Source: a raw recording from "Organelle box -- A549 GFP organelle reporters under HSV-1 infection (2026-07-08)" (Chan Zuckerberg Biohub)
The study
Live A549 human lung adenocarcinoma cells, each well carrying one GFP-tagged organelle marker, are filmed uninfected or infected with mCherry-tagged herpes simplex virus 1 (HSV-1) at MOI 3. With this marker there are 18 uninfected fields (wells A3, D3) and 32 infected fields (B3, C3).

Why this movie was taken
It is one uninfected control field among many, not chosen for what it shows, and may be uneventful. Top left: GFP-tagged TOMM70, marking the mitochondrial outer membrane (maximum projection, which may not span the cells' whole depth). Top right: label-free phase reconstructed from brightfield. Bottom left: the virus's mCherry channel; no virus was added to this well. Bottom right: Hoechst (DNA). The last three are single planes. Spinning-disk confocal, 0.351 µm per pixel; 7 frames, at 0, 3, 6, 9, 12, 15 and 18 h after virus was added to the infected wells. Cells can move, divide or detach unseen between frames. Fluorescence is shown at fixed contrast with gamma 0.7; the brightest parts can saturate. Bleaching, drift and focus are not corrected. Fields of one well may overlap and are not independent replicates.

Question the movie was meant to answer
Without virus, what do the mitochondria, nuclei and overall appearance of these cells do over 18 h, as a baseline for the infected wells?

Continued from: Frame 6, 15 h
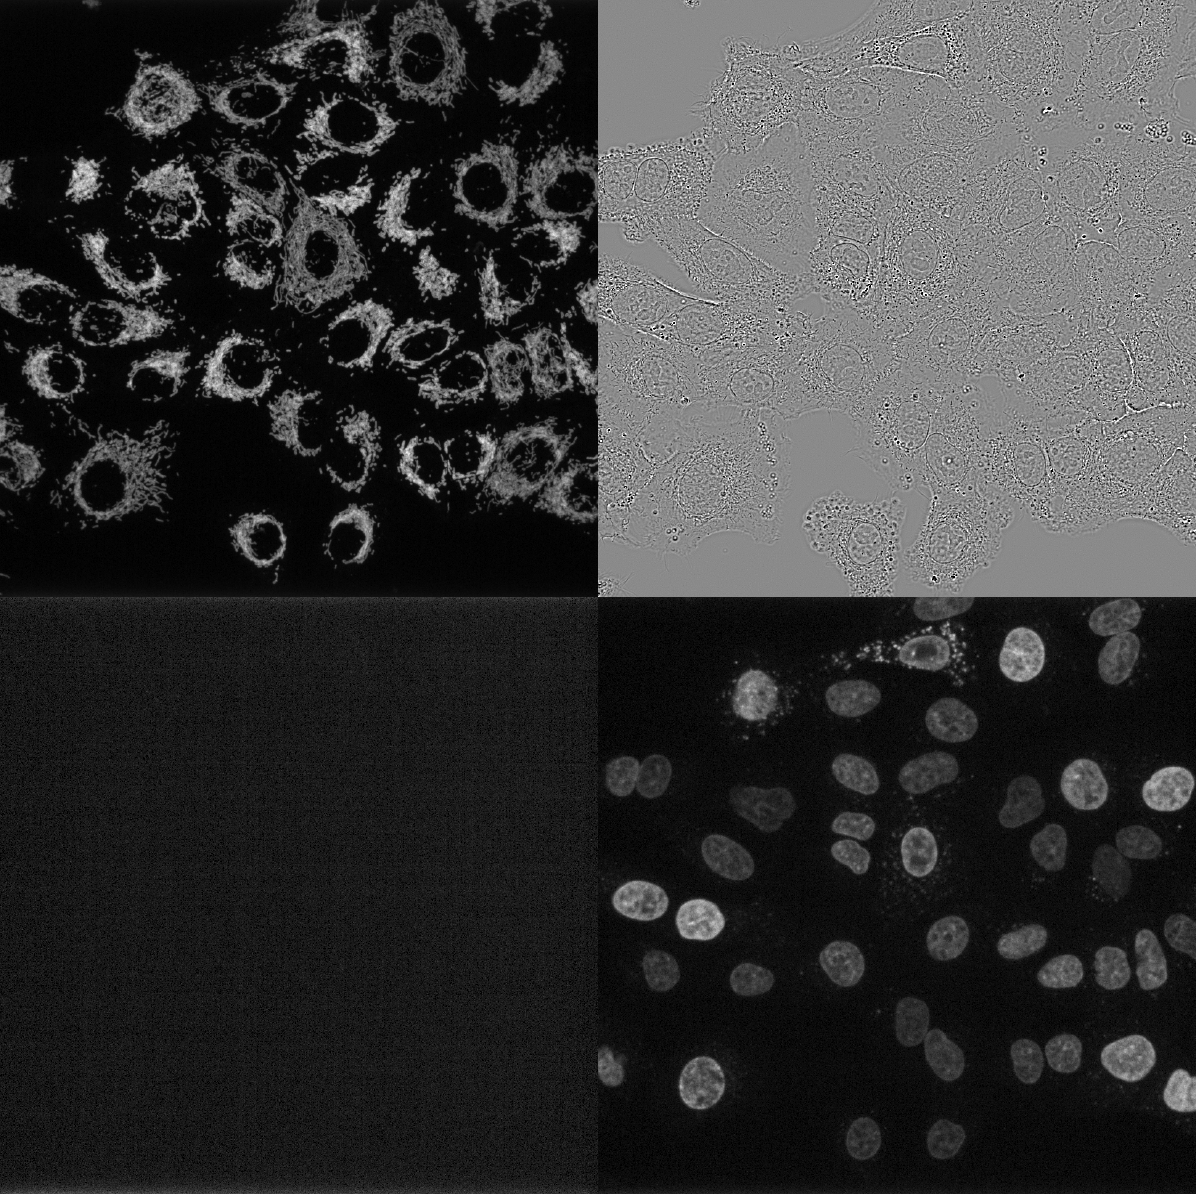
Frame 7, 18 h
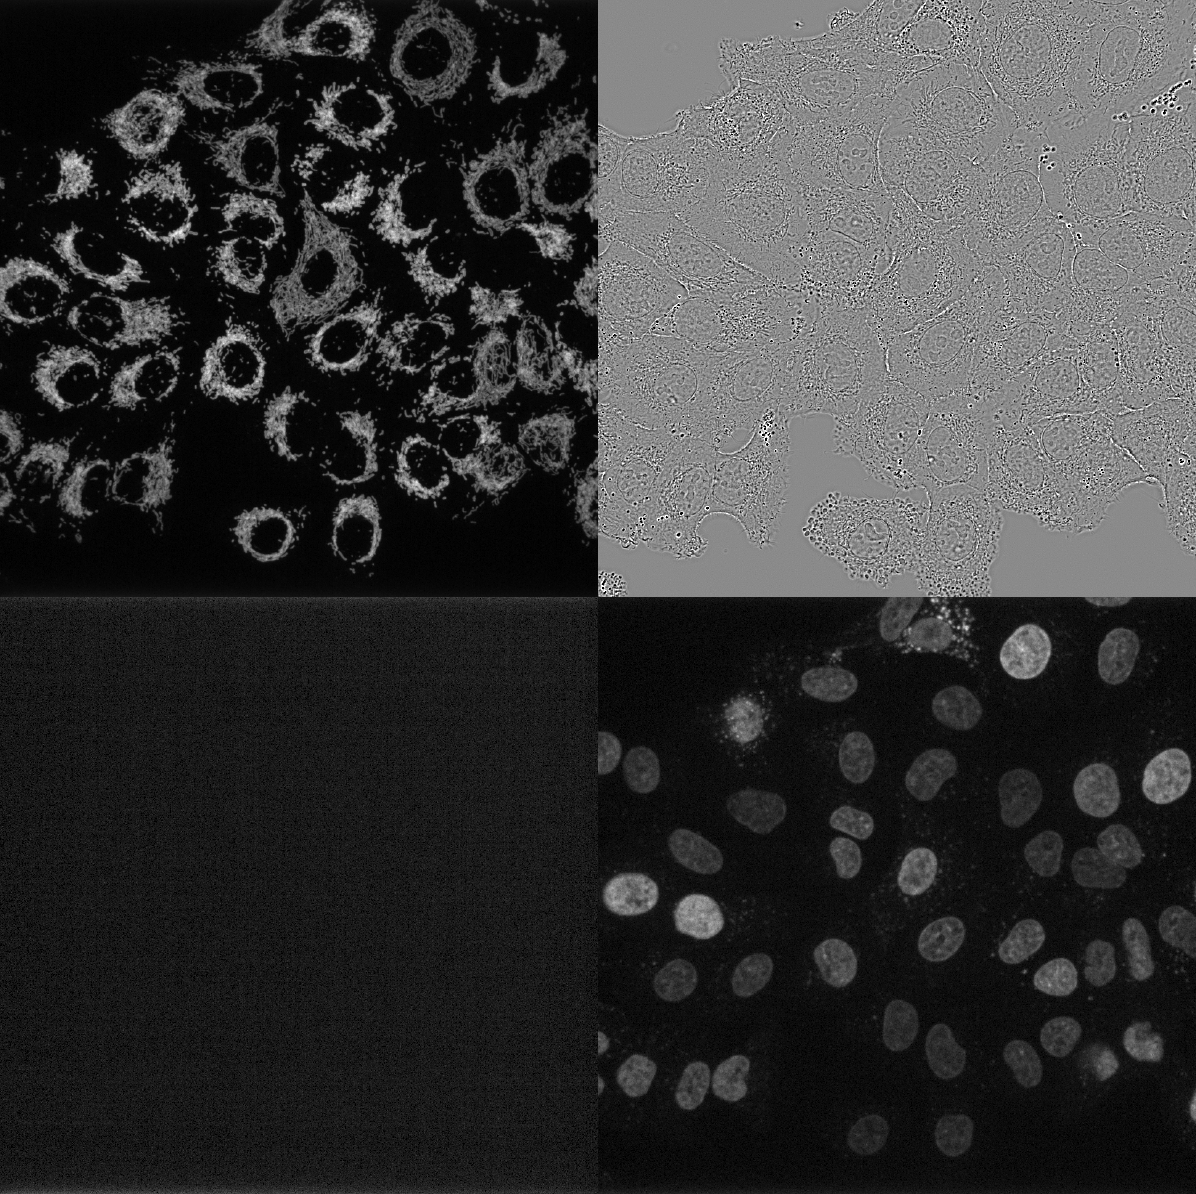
The population keeps growing: two more large cells have apparently completed division between frames, one at the lower left and one at the lower right. Each had a large, bright nucleus of about 260–280 µm² at 15 h, consistent with replicated DNA before mitosis, and now has two smaller nuclei in its place. The lower-left pair carries mitochondria largely on its outer sides, whereas the lower-right pair has tangles of threads over both nuclei, again showing that inheritance layout varies. No cell is clearly in mitosis now.

Some one-sided networks have spread: a cell left of centre has gone from a crescent to a nearly complete ring, while the sisters below it keep their outer crescents. The long-abutting upper-left nuclei have come apart, with a cell border now visible near them, which favours two cells over one binucleate cell. A few cells have shorter, more scattered mitochondria, but their nuclei look intact.

Spreading cells close the gap at the left. Hoechst specks persist around one upper-left nucleus that often lies out of the imaged plane, so its condition is uncertain. mCherry remains at background. The 18 h baseline is therefore proliferation and crowding, with mostly tubular but variable mitochondria and no obvious widespread death.

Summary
These uninfected A549 cells grow, migrate and divide, keeping their TOMM70-marked mitochondria mostly as tubular networks whose layout follows cell shape and, in part, division history. From 0 to 6 h, subconfluent islands reshape, and threads extend along processes, probably on microtubules. The first likely division is inferred at 3 h. At 9 h, mitosis is caught directly: one rounded cell has a metaphase plate and short, dispersed mitochondria, another is in late anaphase, and three others have already become pairs. By 12 h the mitotic cells have decondensed daughter nuclei, two more cells have divided, and three others have rounded; by 15 h those three and a probable prophase cell are pairs. At 18 h two further large nuclei have apparently been replaced by pairs. Visible nuclei rise from roughly 28 to nearly 50, edges included; about 14 divisions, mostly inferred between frames, explain most of this, and cells entering at the edges may add the rest. Many daughters pack mitochondria on their outer sides, but not all do, and one pair of nuclei gained that layout simply by coming together. mCherry stays at background.

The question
This field answers the question clearly in general terms, and partly in detail. Without virus, cells proliferate and crowd together. Interphase nuclei remain intact, mostly oval and sometimes lobed, and mitochondria stay largely tubular, ranging from perinuclear rings to one-sided crescents. The 0 and 18 h frames show the overall change; 9 h shows that rounding, condensed DNA and fragmented mitochondria can be normal mitosis, and 12–15 h show recovery. No widespread death appears. Nuclear Hoechst signal falls to about a third of its starting value here and to just under half in two other uninfected fields, so dimming alone is not a viral sign. In infected wells, lopsided mitochondria, lobed nuclei or a single rounded cell alone should likewise not be scored as viral; one infected field instead showed rising mCherry, no net growth and rim-like Hoechst staining, which is not seen here. Three-hour gaps hide brief events and some lineages, single-plane Hoechst can miss DNA, and one field cannot give baseline rates.

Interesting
1. Nuclear shape and mitochondrial layout may relax together. One left-of-centre cell has a deeply lobed nucleus beside a mitochondrial patch through 12 h. Its mitochondria spread about three-quarters of the way round by 15 h, while the nucleus still looks folded; by 18 h the nucleus is smoother and the ring nearly complete. Mitochondria, or the centrosome gathering them, might indent the nucleus. I am moderately sure of the order but not the cause. Test it with centrosome and lamin markers, frequent imaging and microtubule disruption.

2. Two neighbouring cells at the left keep bright nuclei that enlarge over 18 h, from about 130–150 to 230–250 µm² in the imaged plane, without a visible division. They may be in a long S/G2, arrested or of higher ploidy. Confidence is low, since Hoechst loading also affects brightness. FUCCI reporters, EdU and DNA-content measurement would separate these.

3. One upper cell holds bright perinuclear Hoechst specks throughout, while most neighbours show few. Their signal swings several-fold between frames without a steady rise, which focus could explain. Lysosomal dye trapping is likely, though mitochondrial or cytosolic DNA remains possible. I am confident of the heterogeneity but not its source. Z-stacks, LysoTracker, anti-DNA staining and DNase treatment would test it.

